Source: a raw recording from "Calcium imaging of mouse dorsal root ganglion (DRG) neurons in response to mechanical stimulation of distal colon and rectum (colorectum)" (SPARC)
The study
The authors keep DRGs connected to the colorectum ex vivo, stimulate the colorectum mechanically (distension, mucosal shear) and chemically, and image sensory neurons to characterise colorectal afferents and map them across spinal levels.

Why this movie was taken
It is one recording of many, not chosen for what it shows, and may be uneventful. It is a live T13 ganglion from a male mouse, 18 weeks, zymosan group; VGLUT2 neurons express GCaMP6f (brighter when calcium rises). Few of a ganglion's neurons serve the colon. The stimulus, read from the file name, is mucosal shear (fluid flow along the colorectal lining); onset times are not recorded. Top: widefield fluorescence, reduced in size. Bottom: same field, aligned, each spot's rise over baseline relative to its surroundings (black none, white 4%), lightly smoothed, one contrast throughout. The bottom panel hides field-wide changes; focus shifts, movement or drifting debris can light it up, and rings or crescents appearing with tissue shifts are probably dust on the optics. 175 frames, 0 to 34.8 s as captioned, one kept in 12 of 2100, so brief events can be missed. Scale not recorded; the record's pixel size and frame rate do not fit this file.

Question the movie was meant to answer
Do any spots in this ganglion change calcium signal during the recording, and if so where, when and for how long?

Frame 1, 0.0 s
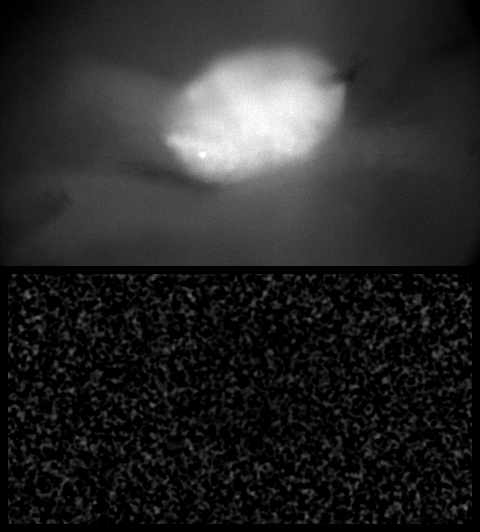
This T13 ganglion houses the cell bodies of sensory neurons, each sending one axon branch to the periphery and one to the spinal cord. The VGLUT2 neurons, which are glutamatergic, carry GCaMP6f, so the packed somata make the ganglion glow as an oval mass, while the fainter bands leaving its two ends are probably the nerve and root. When fluid shears the colorectal lining, mechanically gated channels in mucosal endings should depolarise them. Spikes then travel to the ganglion and, on invading the soma, open voltage-gated calcium channels; GCaMP6f would report this as a fast rise and a decay over about a second or less, longer with sustained firing. Only a few somata here should serve the colon, and in other work zymosan can sensitise colorectal afferents, so responses may be stronger or more frequent than in untreated mice.

At the start the neurons appear quiet: the rise-over-baseline map holds only fine grain, no stronger over the ganglion than outside it, and no soma-sized spot stands out. One compact spot near the ganglion's lower edge is already bright but shows no rise, so it could be a neuron with high resting calcium or reporter level, a damaged cell, or autofluorescent material. Resting glow alone cannot show which neurons are excitable.

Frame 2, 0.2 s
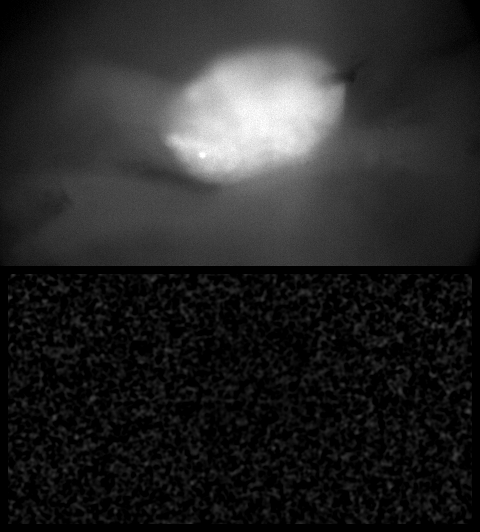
The neurons stay quiet over this first fifth of a second: no soma-sized spot rises above the grain, and the faint speckle is largely redrawn between the two frames, inside the ganglion and outside it alike. What little of it persists is shared by tissue and background, so it comes from the map's smoothing in time. A GCaMP6f transient from a firing neuron would probably outlast this interval and stay fixed on one cell body, so this flicker is better read as camera noise than calcium entry. The compact bright spot near the lower edge shows no rise either, but the interval is too brief to choose among the explanations offered earlier.

Because the stimulus time is unknown, this silence could simply mean that the shear has not begun. It could also mean that few or none of the visible somata serve the stimulated mucosa, or that their calcium rises are too small or too deep for widefield imaging to resolve.

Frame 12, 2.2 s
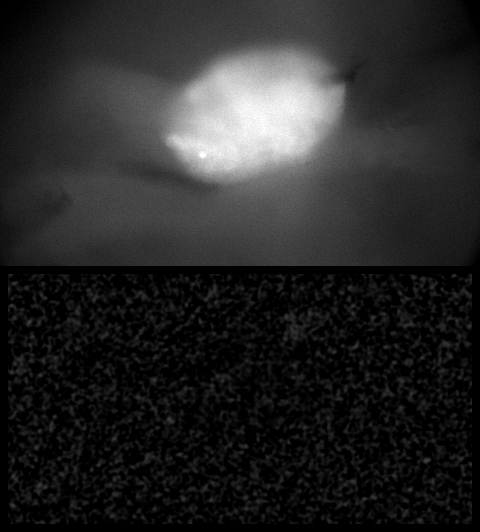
A small region of the ganglion may be starting to take up calcium, near its upper margin on the side of the dark notch. A faint, diffuse patch appears there at about 1.6 s and is still in place, slightly broader and clearer, at 2.2 s. Unlike the grain, it keeps its position, so camera noise is a poor explanation, yet its rise is well below the 4% ceiling.

The patch spans roughly a seventh of the ganglion's length, probably wider than one in-focus soma. It could be a deep neuron blurred by overlying tissue, or several neighbouring cells with weak calcium entry. A slow climb would fit spikes adding up in the soma better than one spike, but a slight tilt or focus shift near this curved margin could produce the same glow. Lasting brightening and decay at that place would favour firing.

Elsewhere no soma stands out, and the compact bright spot stays steady.

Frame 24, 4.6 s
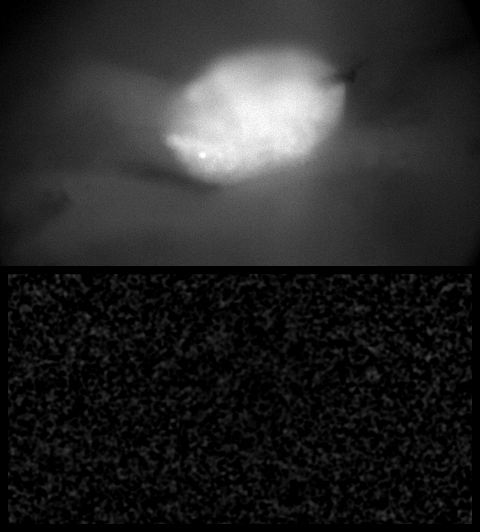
One neuron near the ganglion's upper margin, on the notch side, probably had a weak calcium rise that has now almost ended. The diffuse patch seen at 2.2 s gives way to a compact spot in the same place, strongest near 3.0 s at about a quarter of the 4% ceiling, then fades slowly: it is at less than half its peak by 3.8 s and reaches the grain only around 4.6 s. This narrowing weakens my earlier idea that the patch was too wide for one soma; it could be a single cell with a surrounding blur.

Counting the first glow near 1.4 to 1.6 s, the episode lasted about three seconds, with a climb to the peak and a longer tail. That would suit a short, low-rate burst: calcium enters with each spike, then pumps and buffers clear it as firing slows or stops. The ganglion makes no sudden sideways shift during these seconds and the signal returns to baseline, so displacement is unlikely, though a slight local focus change remains possible because the signal was so small. Nothing links it to shear; spontaneous firing would look the same.

The other neurons show no sustained rise.

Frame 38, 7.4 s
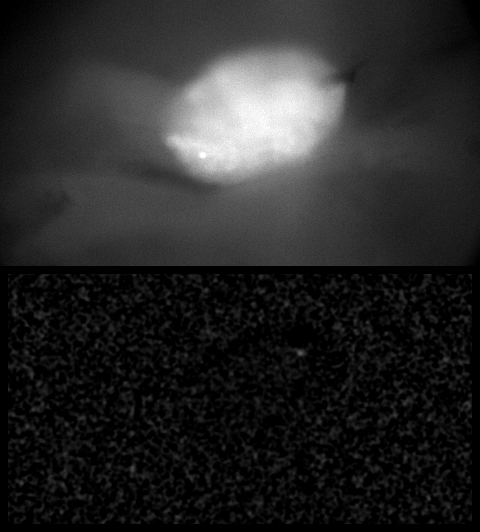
A second probable calcium rise appears in the notch-side part of the ganglion, deeper from the margin than the first. After more than two seconds with no lasting rise in any soma, a compact spot, small enough for one cell body or part of one, emerges from the grain between 7.0 and 7.4 s, still well below the 4% ceiling. An onset within about 0.4 s would suit a neuron whose soma has just been invaded by a few spikes. The spot lies more than one soma width from the cell active near 3.0 s, so it is probably a different neuron.

The tissue just above the spot darkens by about 1% at the same moment, and a faint arc appears toward the notch-side margin. Paired brightening and darkening can come from a slight tilt, so this leaves some doubt. However, the ganglion as a whole does not shift measurably as the spot appears, which makes movement the weaker explanation. Decay at a fixed place, without the dark partner, would favour calcium further. Elsewhere the neurons remain quiet.

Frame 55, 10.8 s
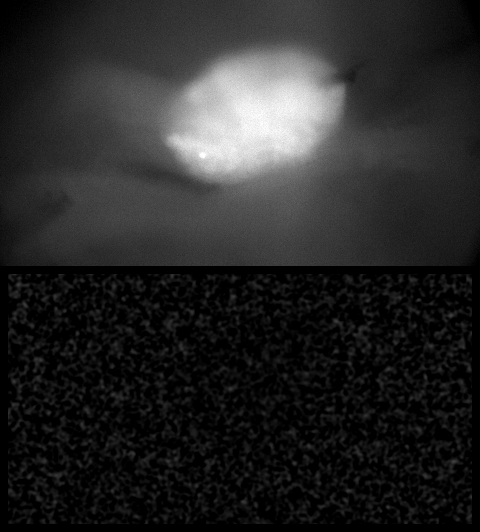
A neuron in the notch-side part of the ganglion probably had a short, weak calcium rise, which has now cleared. The spot seen at 7.4 s stays at the same place and is slightly broader at 8.0 s, while the dark area above it has largely filled in. By 8.6 s the spot is lost in the grain, and it does not return by 10.8 s. Persistence without its dark partner moves the balance toward firing.

The episode lasted a little over a second, from about 7.2 to 8.4 s, which would suit one or a few spikes: calcium channels close as firing stops, then pumps and buffers bring calcium down. Sustained shear-driven discharge would probably hold calcium up for longer, so nothing here points to a maintained response.

A fainter rise appears just beside the compact bright spot at about 9.6 to 10.0 s. It is barely above the grain, but it is compact and fixed, so a neuron there may have fired once or a few times. A faint fleck at 8.6 s lies off the tissue, beyond the dark notch, so it is not a soma. The compact bright spot itself shows no rise.

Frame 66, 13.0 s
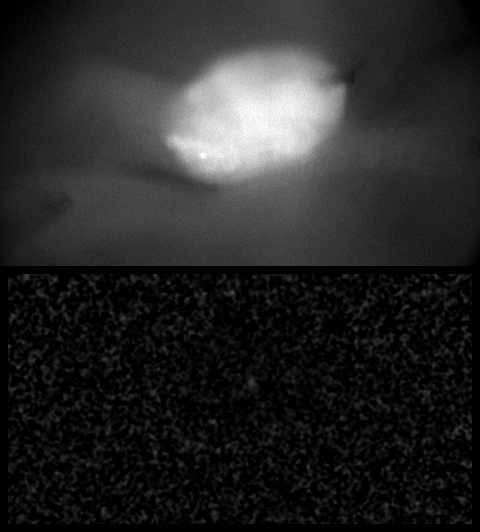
A neuron near the middle of the ganglion may be starting to take up calcium, after about two seconds in which no soma showed a lasting rise. A faint spot, compact enough for one cell body, stands out at 13.0 s but not at 12.6 s, so an onset within about 0.4 s would suit a few spikes invading the soma. It lies away from both earlier episodes, so if real it would probably be a different cell.

One frame cannot establish firing. The rise is far below the 4% ceiling, and slightly darker tissue beside it leaves a small tilt possible. In its favour, the grain is weaker over the bright ganglion than outside it, so a faint spot here is harder to dismiss as noise. Persistence at this place, then decay, would support calcium entry.

The cell responsible for the 7.4 s spot has not visibly fired again, and the compact bright spot still shows no rise.

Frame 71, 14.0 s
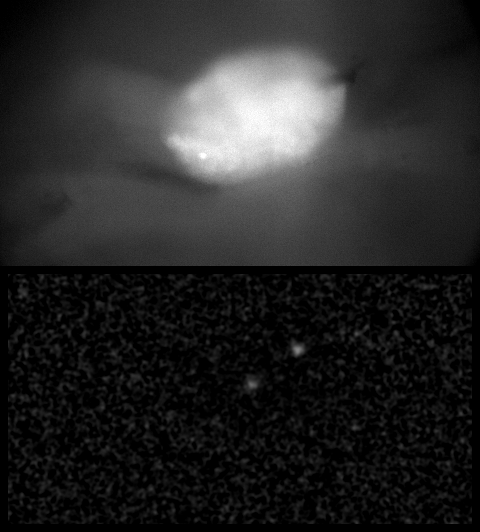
Three neurons are now probably active. The mid-ganglion cell suspected at 13.0 s strengthens by 13.2 s and then holds through 14.0 s, so calcium entry is keeping pace with clearance, or decay is slow. A second compact spot appears in the upper, notch-side part at 13.2 to 13.4 s and climbs steadily through 14.0 s, probably as repeated spikes add calcium faster than pumps remove it. It reaches roughly half the 4% ceiling, the strongest rise so far, although out-of-focus glow dilutes the true response. It lies about half a soma from the 7.4 s spot, so it could be an overlapping neighbour of that cell.

The cell beside the compact bright spot flashes at 13.0 to 13.4 s, at the place of the faint rise near 9.6 s, and then fades. Its abrupt onset and decay within about half a second would suit one spike or a short cluster.

The spots stay fixed without clear dark partners, and their staggered onsets argue against a shared tilt, weakening my concern about movement at 13.0 s. Near-coincident activation could mean that shear reached several colorectal endings, but chance spontaneous firing remains possible without an onset time.

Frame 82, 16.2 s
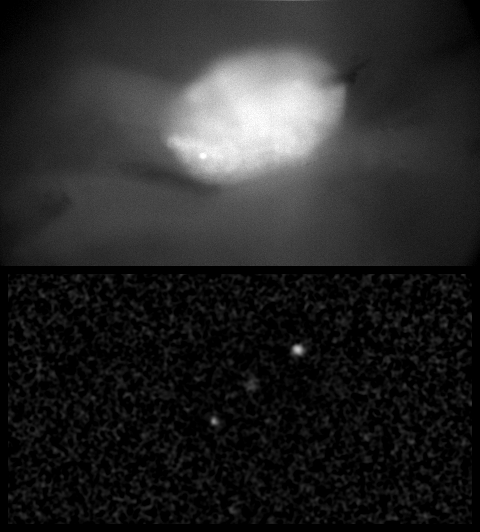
Three neurons have now taken up calcium, each on its own time course. The upper, notch-side cell holds a plateau until about 15.4 s, then climbs again to its strongest rise yet by 16.0 to 16.2 s, still short of the 4% ceiling. Nearly three seconds of elevation with a second climb is hard to get from one spike, so its firing probably continues and has quickened. The mid-ganglion cell stays up through 15.4 s and then dims, as expected if its spiking slows and pumps clear calcium.

The cell just beside the compact bright spot, after a weak flicker near 14.2 s, rises abruptly at 15.0 s, holds, and is brightest at 16.2 s. It occupies the same place as the flash at 13.0 to 13.4 s, so this is the same cell firing again, now for longer. Movement of its bright neighbour could mimic a signal, but the bright spot's position does not jump with these rises, and opposite changes in the other two cells argue against a shared tilt.

This clustering after a quiet period would suit shear reaching several endings with different thresholds or adaptation, but without an onset time it remains a guess.

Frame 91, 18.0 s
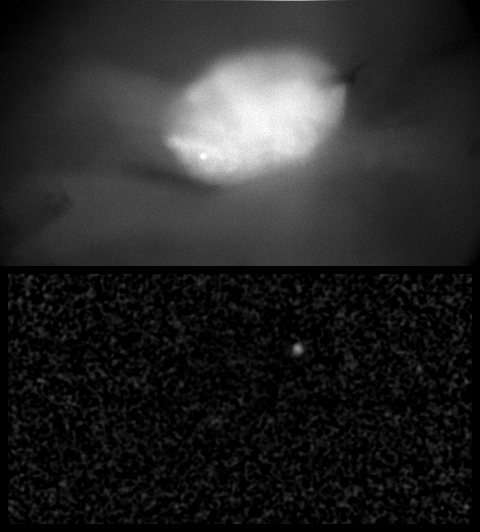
Of the three active neurons, only the upper, notch-side cell still has strongly raised calcium. The mid-ganglion cell fades through 16.4 s and is lost in the grain by 17.2 s, ending an episode of about four seconds. The cell beside the compact bright spot dims by 16.8 s and is back in the grain at 17.2 s, about two seconds after it rose, then flashes weakly again at 17.6 to 17.8 s. That flash is well above the grain and at the same place, so the cell probably fired briefly again. When spiking stops in these cells, pumps and buffers appear to clear the calcium within about a second.

The upper cell has slipped from its 16.2 s peak but still holds roughly half the 4% ceiling at 18.0 s, more than four seconds after onset. Because the other two cleared so much sooner, it is probably still firing at a lower rate, although slower calcium clearance in this soma could also contribute. If shear drives all three, they could be slowly and more rapidly adapting endings, but that remains a guess without stimulus timing.

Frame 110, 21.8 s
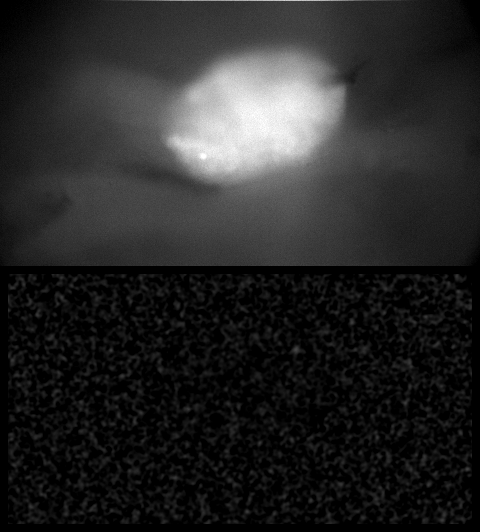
The upper, notch-side neuron is returning to rest, much more slowly than the other two cells did. Its calcium changes little until about 19 s, then falls steadily through 20.0 and 20.6 s, leaving a trace barely above the grain at 21.8 s. The episode has therefore lasted more than eight seconds, the longest here, and the fixed position through such a smooth decline makes a tissue shift unlikely.

A drop this gradual has two readings. The ending could be adapting, so that spikes arrive less and less often and calcium follows the falling rate. Or firing could have largely stopped, leaving a heavily loaded soma to clear slowly, for instance as mitochondria release calcium they took up. The smooth decline, with no new climb, makes me less confident than at 18.0 s that the cell was still firing.

The cell beside the compact bright spot flashes once more, weakly, at 20.8 to 21.2 s, probably a spike or two, while no other neuron shows a lasting rise. The fading of the sustained activity would suit shear ending or endings adapting, but spontaneous bursts running out would look similar.

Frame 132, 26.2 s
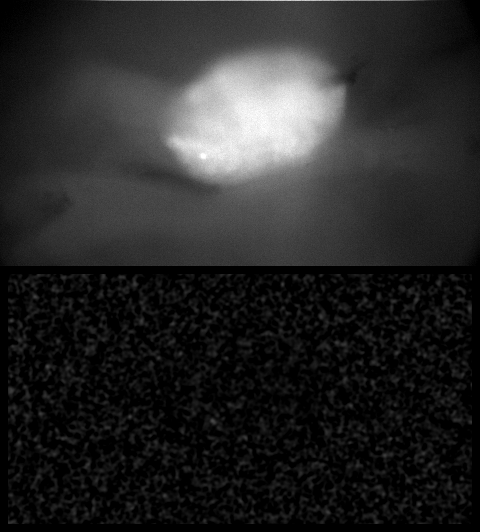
The neuron beside the compact bright spot has fired again, in brief bursts rather than the sustained activity it showed around 15 to 17 s. Its soma glows faintly at 23.2 s, is back in the grain at 24.0 s, then climbs in steps from about 24.8 s to well over half the 4% ceiling at 25.4 to 25.6 s, and is only a trace at 26.2 s. A stepped climb of about 0.8 s suits several spikes adding up, and the fall within about 0.6 s shows that this soma clears calcium quickly. Recurrence at one place, without a dark partner, makes a tilt unlikely, and the bright neighbour does not move with it.

With clearance this quick, its earlier two-second episode probably needed repeated spikes. Intermittent firing like this could be spontaneous or a response to renewed shear.

The upper, notch-side neuron is close to rest by about 23 s, nearly ten seconds after onset, with at most a faint flicker near 23.6 s. The mid-ganglion cell also remains quiet.

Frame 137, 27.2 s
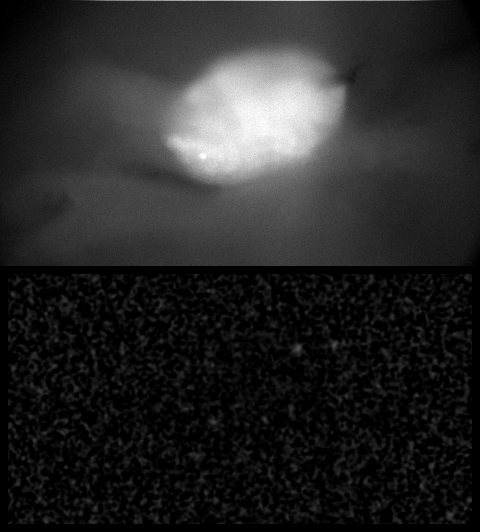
Two neurons are firing again in succession. The cell beside the compact bright spot brightens abruptly at 26.4 s, peaks by 26.6 s and has largely cleared by 27.0 s. A second brief rise about a second after the 25.4 to 25.6 s peak suits repeated spikes or short clusters, with pumps clearing much of the calcium between them.

In the upper, notch-side part of the ganglion, a soma-sized spot is barely visible at 26.8 s, clear at 27.0 s and still there at 27.2 s, below half the 4% ceiling. It sits at the same place as the cell that was active for more than eight seconds, so that cell had recovered rather than being silenced or damaged.

A weaker fleck beside the dark notch is clearest at 27.2 s, but that margin had been creeping brighter for some ten seconds, with faint flecks earlier. Slow drift at this sharp edge explains it better than a new active cell.

Renewed activity could reflect another shear pulse or spontaneous bursting.

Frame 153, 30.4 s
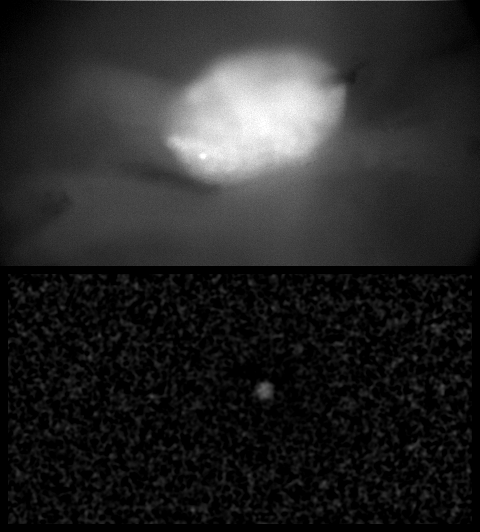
A new neuron near the middle of the ganglion is now taking up calcium steadily, probably through repeated spikes that add it faster than pumps clear it. Its rounded soma is barely discernible at 28.2 s, distinct at 28.8 s, and brightest at 30.2 to 30.4 s, a little under half the 4% ceiling. It is not the cell active from 13 to 17 s: its centre lies more than a soma width away and its outline is about one and a half times as wide, so it is an adjacent, larger or less sharply focused neuron. Its fixed, cell-shaped outline makes a tissue shift unlikely.

The upper, notch-side cell stays weakly raised through 30.0 s and is fading, though not quite at rest, at 30.4 s, so its second episode has lasted over three and a half seconds but stayed smaller than the first. The cell beside the compact bright spot flashes at 27.4 to 27.8 s and more weakly at 28.4 to 28.8 s; with the earlier peaks, this makes four bursts roughly a second apart, though sparse sampling could mislead.

The fleck by the notch comes and goes without a clear transient, as drift at that edge would produce. Renewed activity in two earlier cells and the start of a third could reflect renewed shear or independent spontaneous firing.

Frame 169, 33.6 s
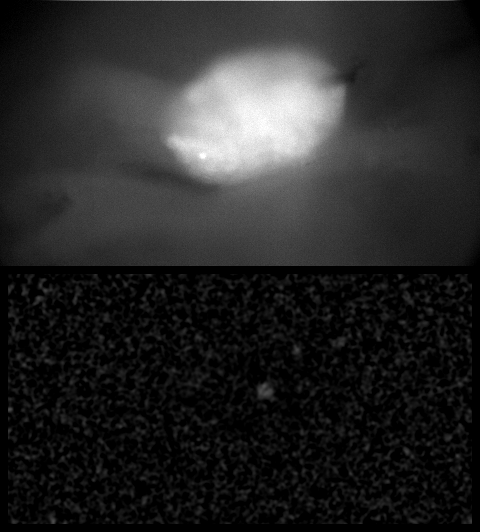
The late mid-ganglion neuron has moved from building up calcium to holding it, so entry and clearance are now roughly balanced, probably because its firing continues at a fairly steady rate. Its soma stays raised in every frame from 30.4 to 33.6 s, with a shallow dip near 31.6 s and a partial recovery by 33.2 s. Now more than five seconds old, this episode has outlasted that of its smaller neighbour at 13 to 17 s. In other work on this preparation, single spikes are resolved up to about 4 Hz, while at 8 Hz they merge into a raised level (PMC6513768), so a plateau like this could be sustained firing too fast to resolve here. Slow clearance in a large soma could also contribute.

The cell beside the compact bright spot shows no further clear flashes, so its run of roughly one-second bursts has probably stopped. The upper, notch-side cell falls to rest by about 31.5 s and then rises weakly at 32.0 to 32.6 s and again near 33.4 to 33.6 s, at its usual place; these look like brief, low-rate firing. The fleck beside the dark notch is present on and off, as edge drift would produce.

One cell sustained while another falls silent would suit endings that adapt differently to shear, or independent spontaneous firing.

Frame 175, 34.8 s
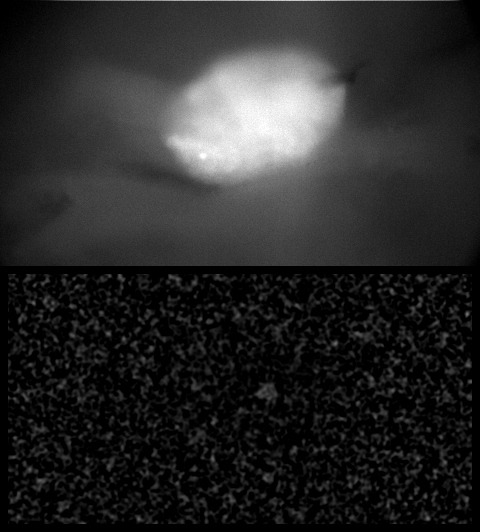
The late mid-ganglion neuron still holds raised calcium when the recording ends, more than six seconds after it became active, so its recovery is never seen. Its soma falls to less than half its plateau between 33.4 and 34.4 s, then partly recovers by 34.8 s. Spikes probably came less often for about a second and may then have picked up, though the last frame is too noisy to be sure of the rebound. The stronger grain at 34.8 s extends beyond the ganglion, so it is noise rather than a general calcium rise.

The fleck beside the dark notch is brightest near 34.0 s and never fully clears. Because this margin has brightened gradually over much of the recording, with no onset and decay of its own, drift at the edge is the likelier cause. The upper, notch-side trace and the cell beside the compact bright spot show nothing clearly above the grain.

Overall, several neurons were probably active at different times: two briefly before 9 s, then the upper cell and the bright spot's neighbour repeatedly, and two adjacent mid-ganglion cells once each. Without stimulus times, shear-evoked and spontaneous firing cannot be separated.

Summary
T13 sensory neurons carry signals from the periphery to the spinal cord. Spikes reaching a soma open calcium channels, so GCaMP6f brightens, then dims as pumps and buffers clear calcium. Probably six neurons changed. Two had weak, single rises early: one near the upper margin (about 1.4-4.6 s) and one in the notch-side part (7.2-8.4 s). The upper, notch-side cell, about half a soma from the second, had the largest and longest rise (13.2-23 s, strongest at 16.0-16.2 s, about 3%), a weaker one from 26.8 to about 31 s, and faint pulses at 32-33.6 s. The cell beside the compact bright spot was intermittent: weakly at 9.6 s, a flash at 13.2 s, about two seconds from 15.0 s, small flashes at 17.6, 21 and 23.2 s, then four bursts from 24.8 to 28.8 s. Two adjacent mid-ganglion neurons were active once each, the first at 13.0-17 s and a wider one from about 28 s to the end.

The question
Yes, spots do change, at the places and times above, for under a second to nearly ten seconds. The same rises appear in the plain fluorescence, and the ganglion drifts by less than a tenth of a soma, so the main ones are not movement. The clearest frame is 16.2 s, with three separate spots; 30.4 s shows the later mid-ganglion cell. The 1.6-4.6 s rise is the least certain. The 7.4 s spot is firmer: in another recording of this ganglion, made during probable distension, a cell at that position is active, as are the two mid-ganglion cells and the bright spot's neighbour. The flecks beside the notch are probably edge drift. How long is answered only partly: sampling is sparse, the last episode is cut off, and the record's frame rate is in doubt. The movie cannot show whether shear caused the activity or whether these cells serve the colon; in tracing work T13 holds far fewer distal-colon neurons than L6 (PMC11263295).

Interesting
1. The neuron beside the compact bright spot fired intermittently for much of the movie, with four late bursts about a second apart. It was also active in the distension recording. In other work some colorectal afferents respond to both shear and distension (PMC6513768), and spontaneous firing is seen in inflamed-paw ganglia (PMC11017743); either could explain it. I am confident of the repeats, less so of the rhythm. All 2100 frames, with stimulus timing and untreated controls, would test it.

2. The late mid-ganglion soma looks about one and a half times as wide as its neighbour, in both recordings, and held a plateau. It could be a larger neuron, whose greater volume per membrane area slows calcium change, or one lying out of focus. Most colorectal neurons are small or medium (PMC6513768), so a truly large cell would be less likely to serve the colon. I am fairly sure of the size difference and unsure of its cause. Confocal imaging and staining for NF200, a marker of myelinated neurons, would help.

3. Two adjacent mid-ganglion neurons were active at different times, eleven seconds apart, which argues for independent inputs rather than coupling. Coupling between satellite glia does rise after colonic inflammation in mice (PMC4602093), so it cannot be dismissed, but I have low confidence in it here. Gap-junction blockers and colonic retrograde tracing could separate these.

